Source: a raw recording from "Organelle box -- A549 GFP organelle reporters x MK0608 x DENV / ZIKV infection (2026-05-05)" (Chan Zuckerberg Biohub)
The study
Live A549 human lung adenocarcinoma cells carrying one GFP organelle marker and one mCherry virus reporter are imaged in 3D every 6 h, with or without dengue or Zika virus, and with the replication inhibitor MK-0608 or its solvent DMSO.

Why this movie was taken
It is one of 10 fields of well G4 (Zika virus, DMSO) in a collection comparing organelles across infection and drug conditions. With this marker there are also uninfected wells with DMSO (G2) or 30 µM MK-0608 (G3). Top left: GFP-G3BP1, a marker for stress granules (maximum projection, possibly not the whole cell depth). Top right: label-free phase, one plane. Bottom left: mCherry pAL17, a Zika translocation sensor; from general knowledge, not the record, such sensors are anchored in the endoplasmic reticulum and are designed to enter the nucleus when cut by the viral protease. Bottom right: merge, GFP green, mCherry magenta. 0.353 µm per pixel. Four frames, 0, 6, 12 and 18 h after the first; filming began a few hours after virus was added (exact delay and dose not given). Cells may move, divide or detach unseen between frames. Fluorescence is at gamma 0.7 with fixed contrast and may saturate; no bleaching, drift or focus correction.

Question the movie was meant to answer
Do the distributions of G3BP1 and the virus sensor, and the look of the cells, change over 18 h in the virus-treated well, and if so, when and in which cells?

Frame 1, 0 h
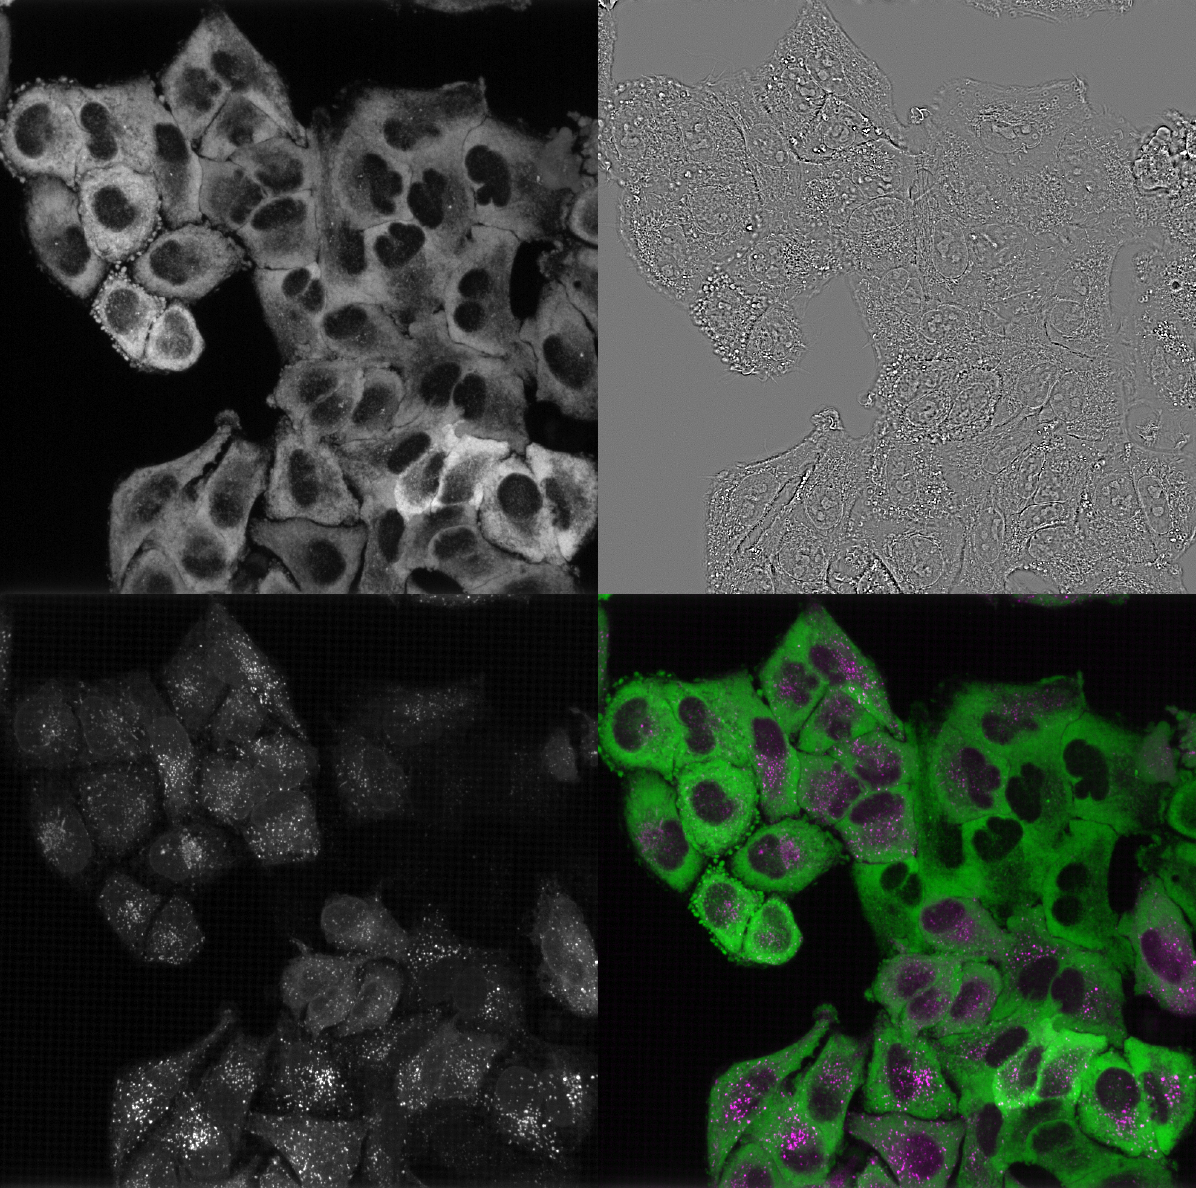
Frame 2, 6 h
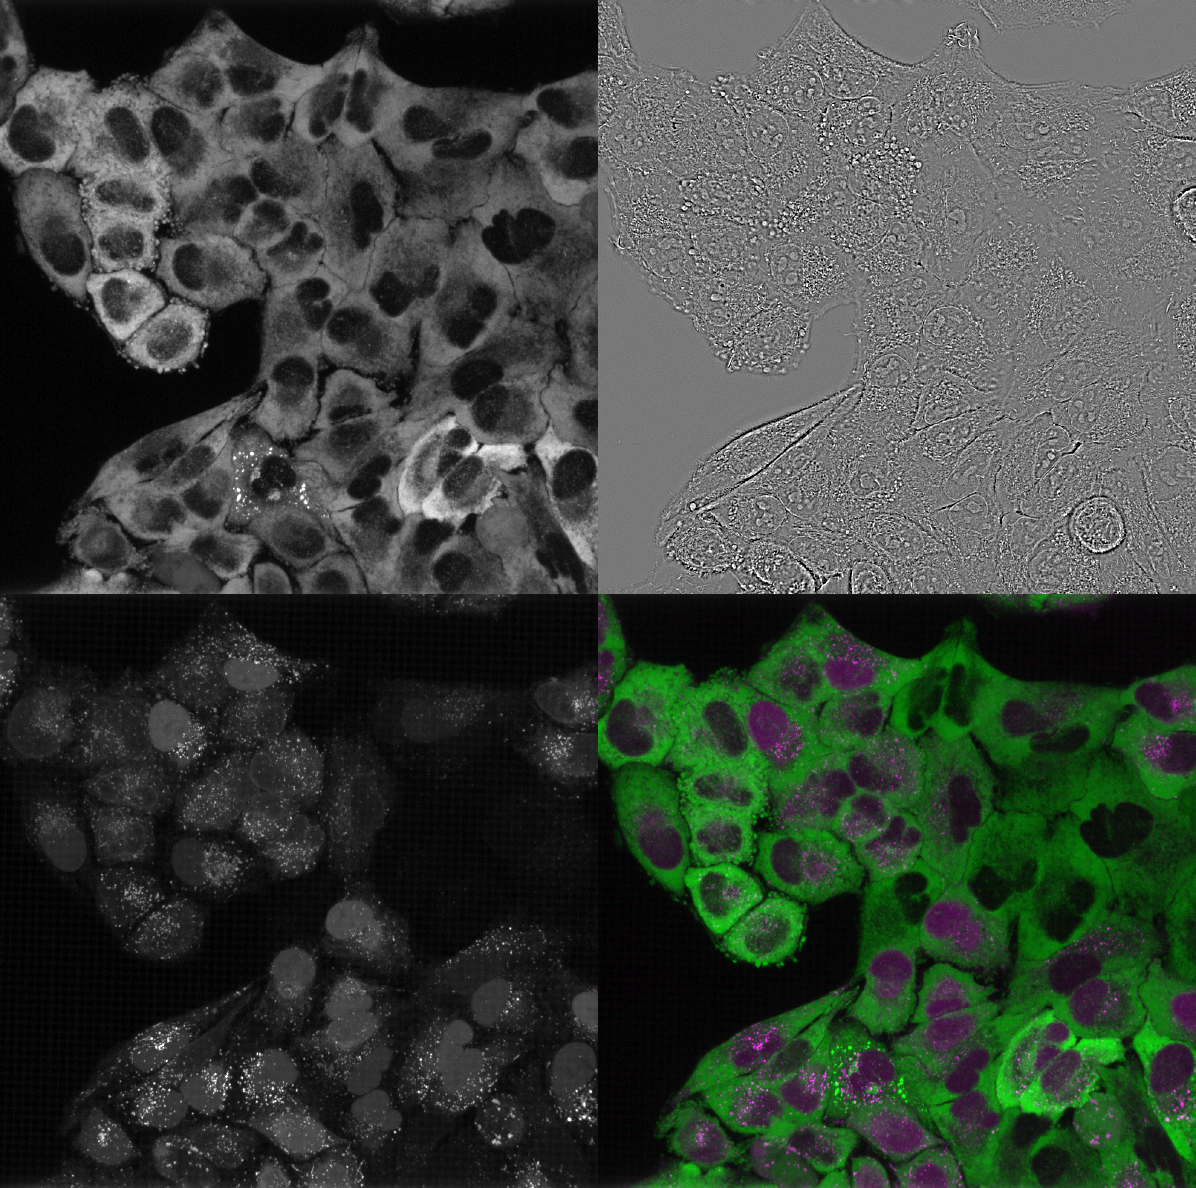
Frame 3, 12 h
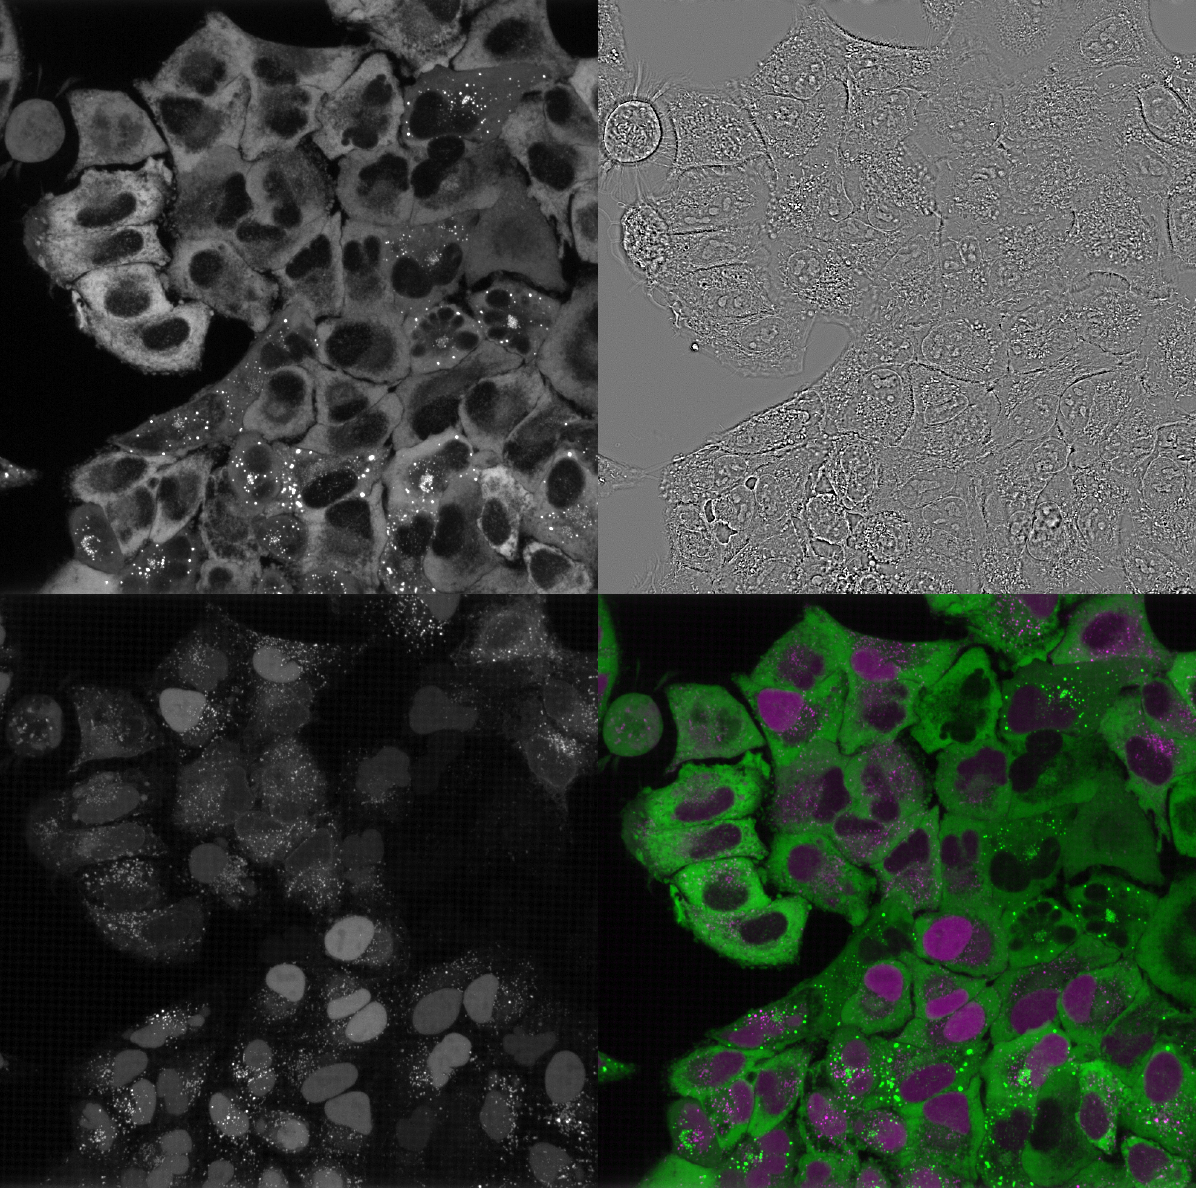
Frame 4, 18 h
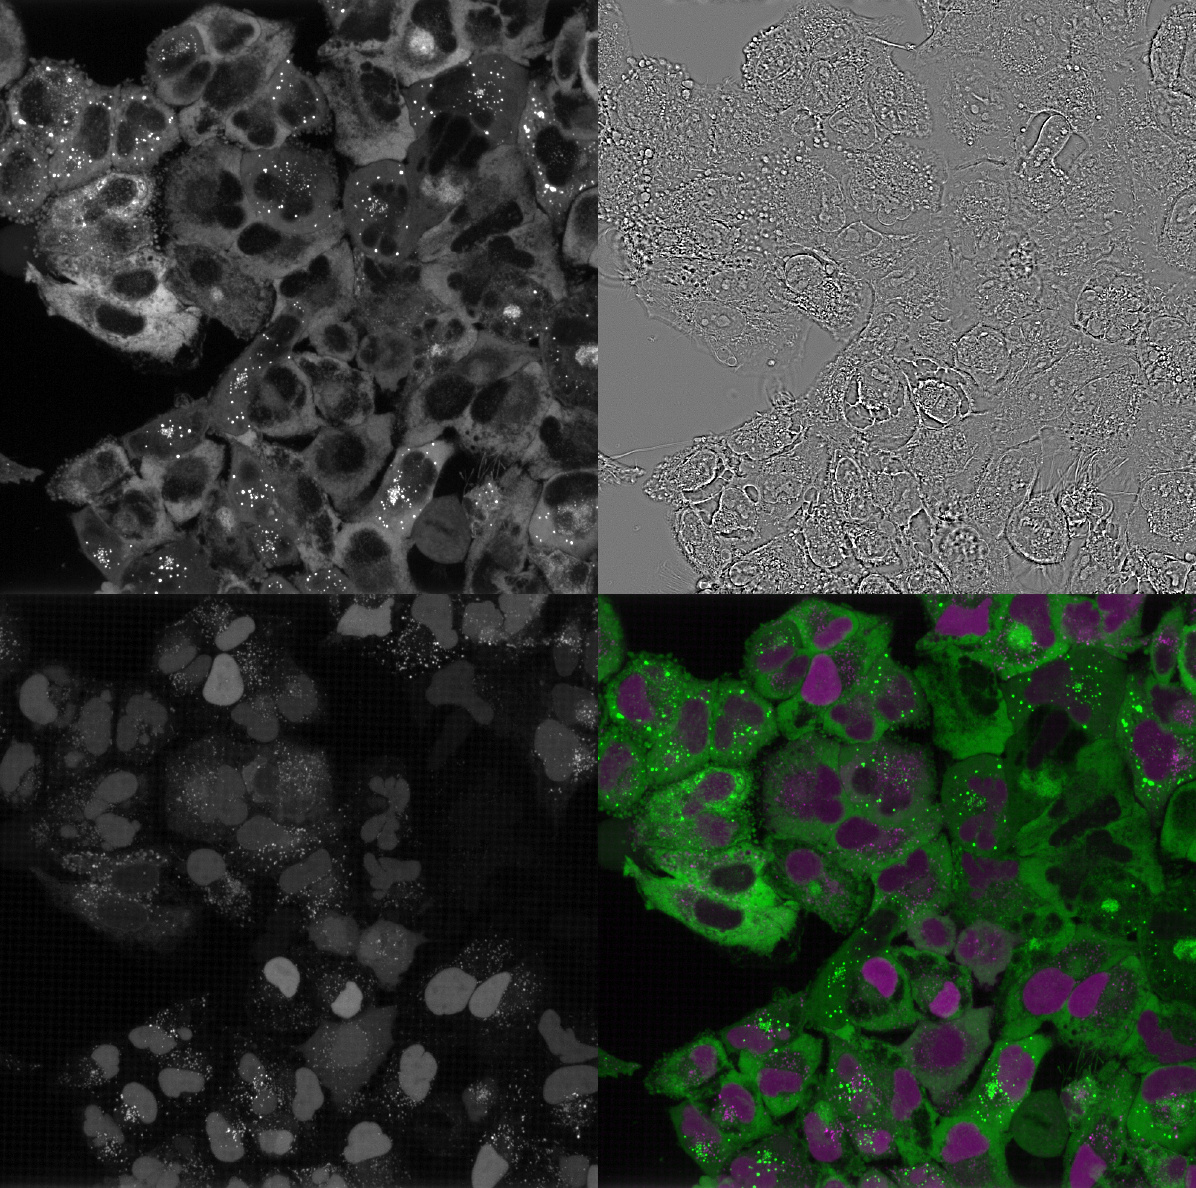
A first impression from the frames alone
G3BP1 collects in one compact juxtanuclear cloud rather than scattered granules. Seen: a cloud lies in a central low-sensor cell at 12 h. By 18 h several cells hold a broad, bright, fuzzy-edged mass beside the nucleus with few peripheral granules, while other cells in the same field keep scattered round granules. Inference: these are two different G3BP1 assemblies or two stages of one. The cloud might be G3BP1 at viral RNA sites, coalesced granules moved by microtubules, or an aggresome. Its presence in cells with little sensor means the sensor cannot report whether they are infected.

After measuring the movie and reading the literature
Zika-infected cells gather G3BP1 beside the nucleus
In three filmed fields of one Zika-treated well, 20 cells picked by eye held the stress-granule protein G3BP1 in one patch beside the nucleus at 18 h, a form not seen in three uninfected fields; what the patch contains was not tested.

The tests that would name this structure could not be run: staining for dsRNA, NS3, PABPC1, p62 and vimentin, z-stacks, and imaging every 10 minutes. Two automatic detectors also failed to separate infected from uninfected fields, because thick cytoplasm scores like a cloud. What follows rests on inspection and on measurements of structures picked by eye.

Stress granules are condensates that form when translation stalls, and G3BP1 is a core component. By 12 to 18 h many cells in this Zika-treated well carry round G3BP1 granules, and some hold one broad cloud beside the nucleus. The first reader's observation is confirmed. I listed 20 clouds in three fields of this one well at 18 h and saw none in three uninfected fields over 12 field-frames. I counted no cell totals.

Compared with 23 granule clusters, clouds are smoother (0.155 v 0.589) and wider (5.6 v 3.5 um), with fewer granules nearby (4.5 v 15). The groups were chosen on appearance, and 3 of 20 clouds are still granular, so this does not prove two separate kinds. GFP is a maximum projection. In 10 of 10 profiled clouds the core is at least 2.2 times the outer shells, which makes mere thickness unlikely, but without free GFP or a stack it is not excluded.

Most clouds, 16 of 20, have sensor-positive nuclei nearby by a proxy that neighbours can contaminate. Only two or three main-field cells are sensor-poor, one faintly positive. Low sensor expression is the simpler reading of these.

Traced back 6 h, 3 of 10 clouds had granules at the same place, 4 had a cloud or pale patch without obvious granules, 2 had neither and 1 was untraceable. A granule-to-cloud change is possible in a minority and not shown as a rule.

The leading inference, about 40%, is G3BP1 at or inside the viral replication compartment. G3BP1 was reported with dsRNA in infected Huh7 cells. Against it: no G3BP1 enrichment in replication organelles was reported in infected A549; only 4 of 20 clouds reach the published compartment size; the sensor is not enriched in the cloud; and a dim ring is clear in 3 of 10. Clustered granules, at about 30%, are a close rival.

The record has no paper. The nearest opened work is PMC6613768, which already reports G3BP1 relocation in Zika infection. What is left as new is the live view in A549 and the possible conversion.

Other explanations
1. Stress granules clustered, coalesced or ageing at the centrosome, unrelated to replication sites (about 30%). For: 3 of 10 traced clouds had granules there 6 h earlier; 3 of 20 remain granular; small size. Against: 4 of 10 had a cloud or pale patch without obvious granules, 2 of 10 neither. Needs frames every 10 min and cycloheximide.
2. Aggresome, autophagic or dying-cell collection of GFP-G3BP1 (about 17%). For: juxtanuclear; some cells rounded or blebbed (other3 419,371). Against: several cloud cells are flat and attached. Needs p62 and vimentin.
3. Cytosol trapped in rearranged ER, or thick cell centre in projection (about 10%). For: maximum projection; low-contrast central patches in infected cells (e.g. weakest clouds 1.4-1.9x). Against: 10 of 10 profiled cores are at least 2.2x the outer shells; control wedges are irregular and lie at cell borders. No free GFP or z-stack, so not excluded.
4. Drift, saturation or display (<3%): estimated shifts 0-5 px in main but up to 34 px in one control; most clouds unsaturated; same contrast in all movies.
The reader's claim that the sensor cannot report infection is weakened, not refuted: low sensor expression fits the 2-3 sensor-poor cells.

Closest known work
Nearest: PMC6613768 (opened by passages; figures not seen). ZIKV, Huh7, fixed at 1 day; G3BP1 diffuse in mock, strong colocalisation with dsRNA, some with NS5, cofractionates with replication complexes; the Fig. 5A caption suggests it shows this. Same: G3BP1 relocates in ZIKV infection. Differs: cell line, fixed cells. Left as new: live appearance in A549 and a possible granule-to-cloud change in 3 of 10 traced clouds.
PMC10830107 (opened by passages): A549, ZIKV; SGs in 10% of infected cells, G3BP1 not enriched in replication organelles; disagrees with the leading reading.
PMC10754076 (opened by passages): ER clusters merge into a perinuclear ZIKV compartment of 50-300 um2; most clouds here are smaller.
PMC11578589 (opened by passages): IGF2BP2 moves to the perinuclear ZIKV compartment; no G3BP1 passage returned.
PMC13517270 (opened by passages): NS3-driven compartment-like structure, centrosome association.
PMC11962251 (review, opened by passages): SG proteins recruited to viral compartments.
PMC5533921 (Hou 2017): not available. Xia 2015, DENV G3BP1 granules in lung cells: cited in the review, not opened. PMC7008361: abstract only.

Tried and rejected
Two automatic detectors: counts did not separate infected from uninfected fields, because thick cytoplasm also scores; this speaks against any automatic claim of absence in controls. Sensor difference between cloud and granule cells: p=0.051, leaky proxy, not claimed. Sensor enrichment in the cloud: none. Dim ring around clouds: 3 of 10, so not a general feature. Replication-compartment size: met by 4 of 20. RNase L bodies as the identity of the round granules: possible in A549, untestable here. One run failed on import.

